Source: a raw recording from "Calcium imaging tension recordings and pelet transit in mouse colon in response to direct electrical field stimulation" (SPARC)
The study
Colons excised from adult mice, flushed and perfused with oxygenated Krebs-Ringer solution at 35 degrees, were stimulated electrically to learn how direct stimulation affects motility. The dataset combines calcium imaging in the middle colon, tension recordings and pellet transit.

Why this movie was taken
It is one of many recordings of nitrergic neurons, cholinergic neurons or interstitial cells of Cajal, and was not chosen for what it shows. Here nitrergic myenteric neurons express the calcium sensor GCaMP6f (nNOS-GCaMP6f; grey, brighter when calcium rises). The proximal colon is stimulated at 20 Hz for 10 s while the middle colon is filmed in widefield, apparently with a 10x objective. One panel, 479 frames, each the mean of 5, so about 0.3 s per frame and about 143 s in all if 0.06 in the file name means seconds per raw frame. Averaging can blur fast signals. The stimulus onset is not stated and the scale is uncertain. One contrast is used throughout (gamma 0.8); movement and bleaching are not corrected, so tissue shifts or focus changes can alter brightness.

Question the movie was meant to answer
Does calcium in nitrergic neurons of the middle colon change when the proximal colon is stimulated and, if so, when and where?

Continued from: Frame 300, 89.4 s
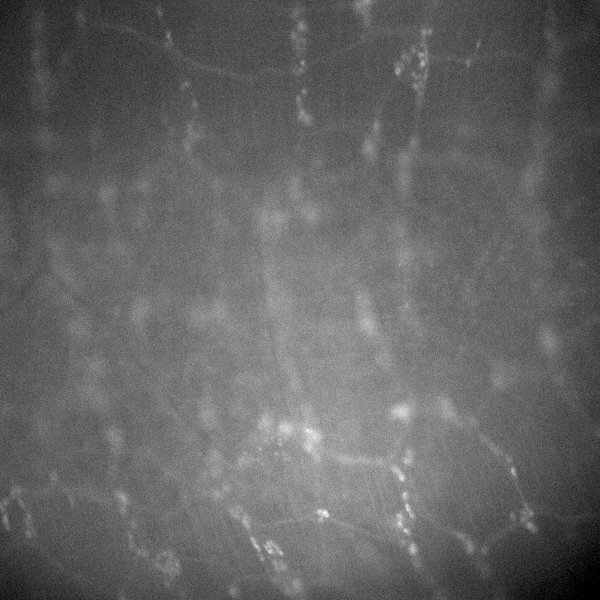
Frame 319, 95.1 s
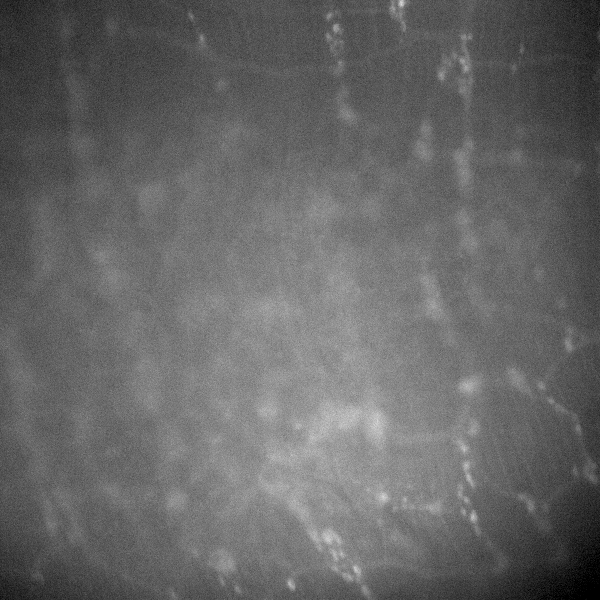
The colon muscle probably starts a third large movement, again without a visible shared calcium rise in the nitrergic neurons. The plexus is almost still until about 90.3 s, then slides along the presumed long axis, more slowly than in the earlier lurches. Lower ganglia travel about one and a half times as far as upper ones, so the wall shears or rotates. Mostly after 93.3 s, ganglia come about 5 to 8% closer around the circumference in the chains on the leading side, but only 1 to 2% elsewhere, which fits early local circular shortening or tilt.

Large movements now begin near 52, 71 and 90 s. Their spacing of about 20 s is roughly four cycles of the 5 s beat, which continues with another pull near 92 s, so slow grouping of phasic contractions or one long motor complex would fit; stimulation could have started either.

Central neurons blur, most strongly near 92 s, as the wall bows, and most of the neurons that had been bright cannot be separated from the haze. Bead-like puncta between lower ganglia sharpen while neighbouring neurons soften, so they probably lie at another depth rather than firing. Calcium in the centre cannot be judged here.

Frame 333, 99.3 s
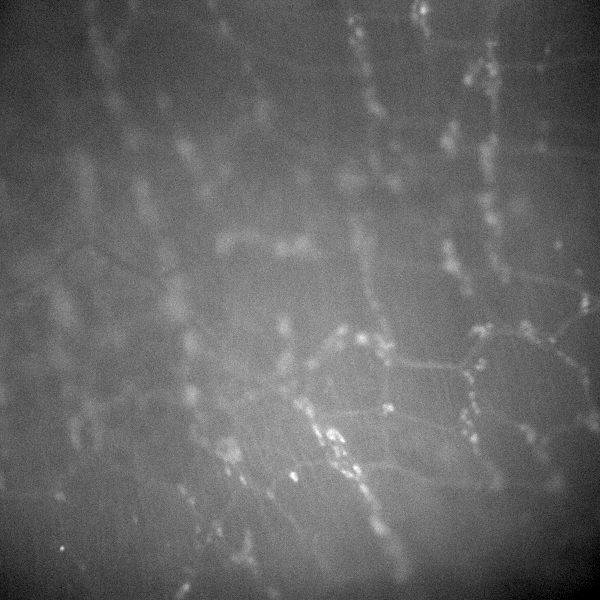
The circular muscle now probably contracts hard for a third time, confirming that the slide was its lead-in, while the nitrergic neurons show no separable calcium rise. Ganglia in the chains that can be followed draw about 19 to 20% closer around the circumference, with less shortening at their upper ends. Long-axis spacing changes only a few percent. The lower plexus accelerates until about 97 s, then slows but is still moving at 99.3 s. Similar shortening in neighbouring chains suggests broader contraction than the first, although rolling may exaggerate it.

Peak speeds near 54, 75 and 97 s mark three strong contractions about 21 s apart. Interstitial cells alone would not set that interval, because they cycle about every 4 to 5 s (PMC11937701, PMC7806270). A single evoked motor complex with several phases is plausible: complexes in related preparations last about 30 to 40 s (PMC11937701).

After the greatest blur near 96.6 s, central neurons and linking bundles sharpen together, so their brightening is mainly focus. The bead-like puncta fade as nearby neurons resolve, supporting different depths.

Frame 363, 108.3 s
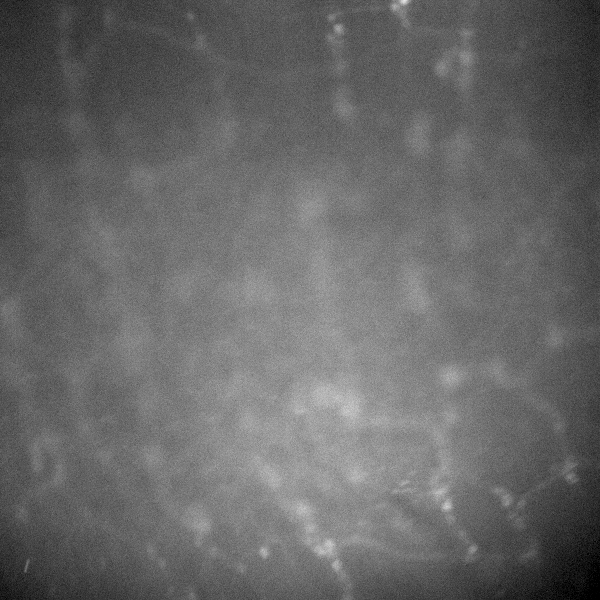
The circular muscle ends its third contraction, and its relaxation is cut into steps by the continuing 5 to 6 s beat. The nitrergic neurons show no separable calcium rise. The wall barely moves until 100.8 s, and by 102.3 s the ganglia are about 6 to 9% further apart around the circumference. By 103.8 s they have drawn back to about the contracted spacing, with focus largely restored, as if a brief renewed contraction arrived; a transient tilt could mimic this. They then separate by roughly 18% by 108.3 s, mostly before 105.3 s, while long-axis spacing hardly changes.

The interruption comes about 6 s after the pull near 97.5 s, close to the rhythm that has shaped the wall's movement since the start. Phasic contraction paced by interstitial cells, riding on fading tone, therefore explains the two steps more simply than a second neural burst, although a neighbouring contraction could have tugged this segment.

Central neurons soften at 102.3 s, sharpen at 103.8 s and blur again, following wall position rather than firing. Bead-like puncta beside the lower ganglia reappear as the neurons blur, again supporting different depths. The final blur hides any nitrergic activity that might assist relaxation.

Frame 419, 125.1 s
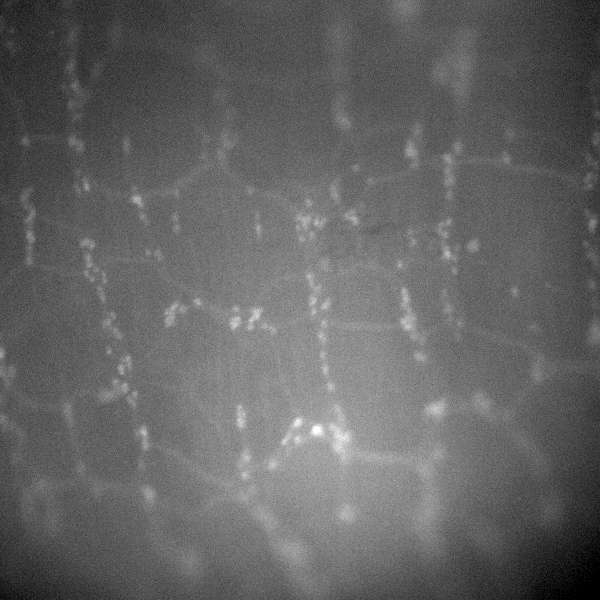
The circular muscle keeps relaxing, but it still twitches in rhythm, most strongly near 120 s, while the nitrergic neurons show no shared calcium rise. Central ganglia spread about 6% around the circumference by 125.1 s. Chains on one side are pulled along the circumference near 109.5, 114.3 and 120.3 s, about every 5 to 6 s. In the last of these they travel several times farther than the central ganglia, streak, and return within about 2 s, which suggests a brief circular contraction strongest toward one end of the field. No fourth contraction on the scale of the earlier three appears, so those look like a finite bout superimposed on an ongoing beat.

Between about 118.5 and 119.7 s the centre turns sharp as the upper and lower margins blur. Manual refocusing or movement toward or away from the objective would explain this, so that brightening is not firing. The puncta vanish as neurons resolve, again placing them at another depth.

With the centre in focus, most neurons look alike, in rings, and the conspicuous neuron again stands out. None of the other neurons that fired through the first contraction is clearly raised. By 125.1 s the wall drifts around the circumference, blurring the lower plexus.

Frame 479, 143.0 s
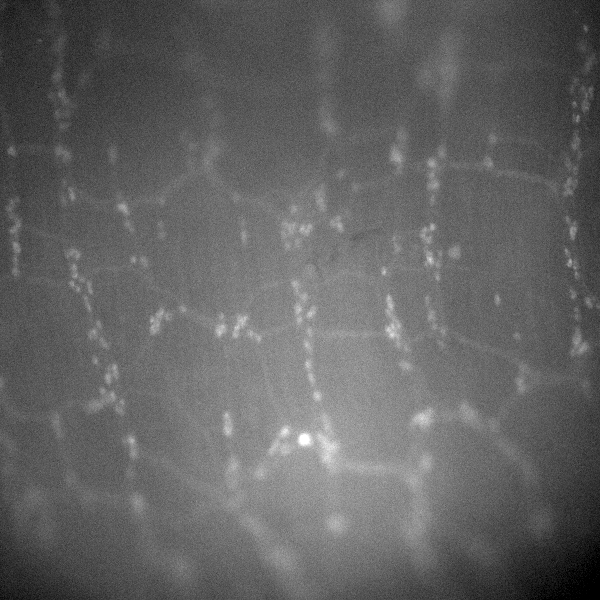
The colon wall stays mostly relaxed but keeps twitching, while the nitrergic neurons show no shared calcium rise. The lower plexus sharpens at 128.0 s and blurs at 131.0 s as the segment slides, so that brightening follows focus. Small pulls on the side chains continue near 128 and 133 s, and a stronger one comes at 140 to 141 s: ganglia on one side shift several times farther around the circumference than those opposite, streak that way, then return by 143.0 s. This suggests rhythmic circular muscle contractions strongest toward or beyond one end of the field, with interstitial cells as the probable pacemaker. The hard bout has therefore faded without motility stopping altogether.

The conspicuous neuron stands out from its softened neighbours, but it again reaches the top of the display range, so a private calcium rise, a change of depth and constant high expression cannot be separated.

Overall, the nitrergic neurons responded twice: nearly all together from about 37.4 to 50 s, then a minority during the first strong contraction until about 71 s. The first response preceded the strong contractions, and its timing recurs in sister recordings, which supports stimulation as its cause.

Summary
Nitrergic neurons of the myenteric plexus, mostly inhibitory motor neurons in other work, release nitric oxide to relax the colon's muscle. GCaMP6f reports their spiking as calcium rises. From 0 to about 34 s the wall beat gently about every 5.4 s, probably phasic muscle contractions paced by interstitial cells of Cajal, with no shared neuronal response. From about 37.4 s calcium rose almost everywhere within a second or so: median contrast reached 1.6 to 1.7 times baseline near 40 s, in cell bodies, axon bundles and fine muscle fibres. It sagged to 1.4 by 49 s and collapsed to about 1.1 by 50.9 s. The side-chain beat nearly vanished during this response.

From about 52.5 s the circular muscle probably contracted hard three times, moving fastest near 54, 75 and 97 s. During the first contraction most neurons sat at or below baseline, but a minority stayed high or rose anew, about 1.8 times baseline by 64 to 66 s, and faded together by about 71 s. Motion and defocus hid central neurons through most of the later two contractions. The beat, at about 5 to 6 s intervals, shaped the relaxations and continued as twitches near 120 and 140 s. By 143.0 s most neurons again resembled their state at 0.0 s.

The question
Yes: calcium in nitrergic neurons of the middle colon rises from about 37.4 s until about 50 s, across all ganglia in view, with about 85% of tracked sites exceeding 1.2 times baseline and no resolved direction of spread. Little movement, unchanged sharpness and a gain in total light exclude focus. Three other nitrergic recordings and one cholinergic recording brighten and fall at nearly the same frames, about 36.5 to 37.7 and 49 to 50 s, so the response is very probably locked to the stimulus. A 10 s train seen as 12.5 s suggests that the labelled clock runs about a quarter long; corrected, the rise falls near 30 s, the stimulus time used in related work (PMC11937701). Contraction followed about 15 labelled seconds after the rise. No onset is marked in this file, so this remains an inference. A second, selective response accompanied the first contraction. After 73 s, defocus could hide others.

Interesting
1. Most nitrergic neurons fall to baseline just before the first contraction, while a minority fire through it and stop near 71 s. Related work describes 'off' and 'on' nitrergic neurons with this behaviour (PMC11937701). I am fairly confident of the split, less so of each cell's onset, because the tissue was moving. Registering against a calcium-insensitive marker and staining the same cells for subtype would settle it. Paralysing the muscle with L-type blockers is risky, since these also silence the neurons (PMC11937701).

2. The 5 s beat flattens while the nitrergic neurons are active and returns afterward. Nitrergic suppression of interstitial cells could do this, as in tonic inhibition (PMC6416298), but the beat was already weakening near 34 s, so the link is a guess. Repeating with nitric oxide synthase blocked, and imaging interstitial cells, would test it.

3. The conspicuous neuron outshines the rest before 73 s and again after about 120 s, but not at 84.7 s beside resolved neighbours. It reaches the top of the display range, so steady calcium, over-expression, damage and depth cannot be separated. Unclipped raw data and a dead-cell dye would help.

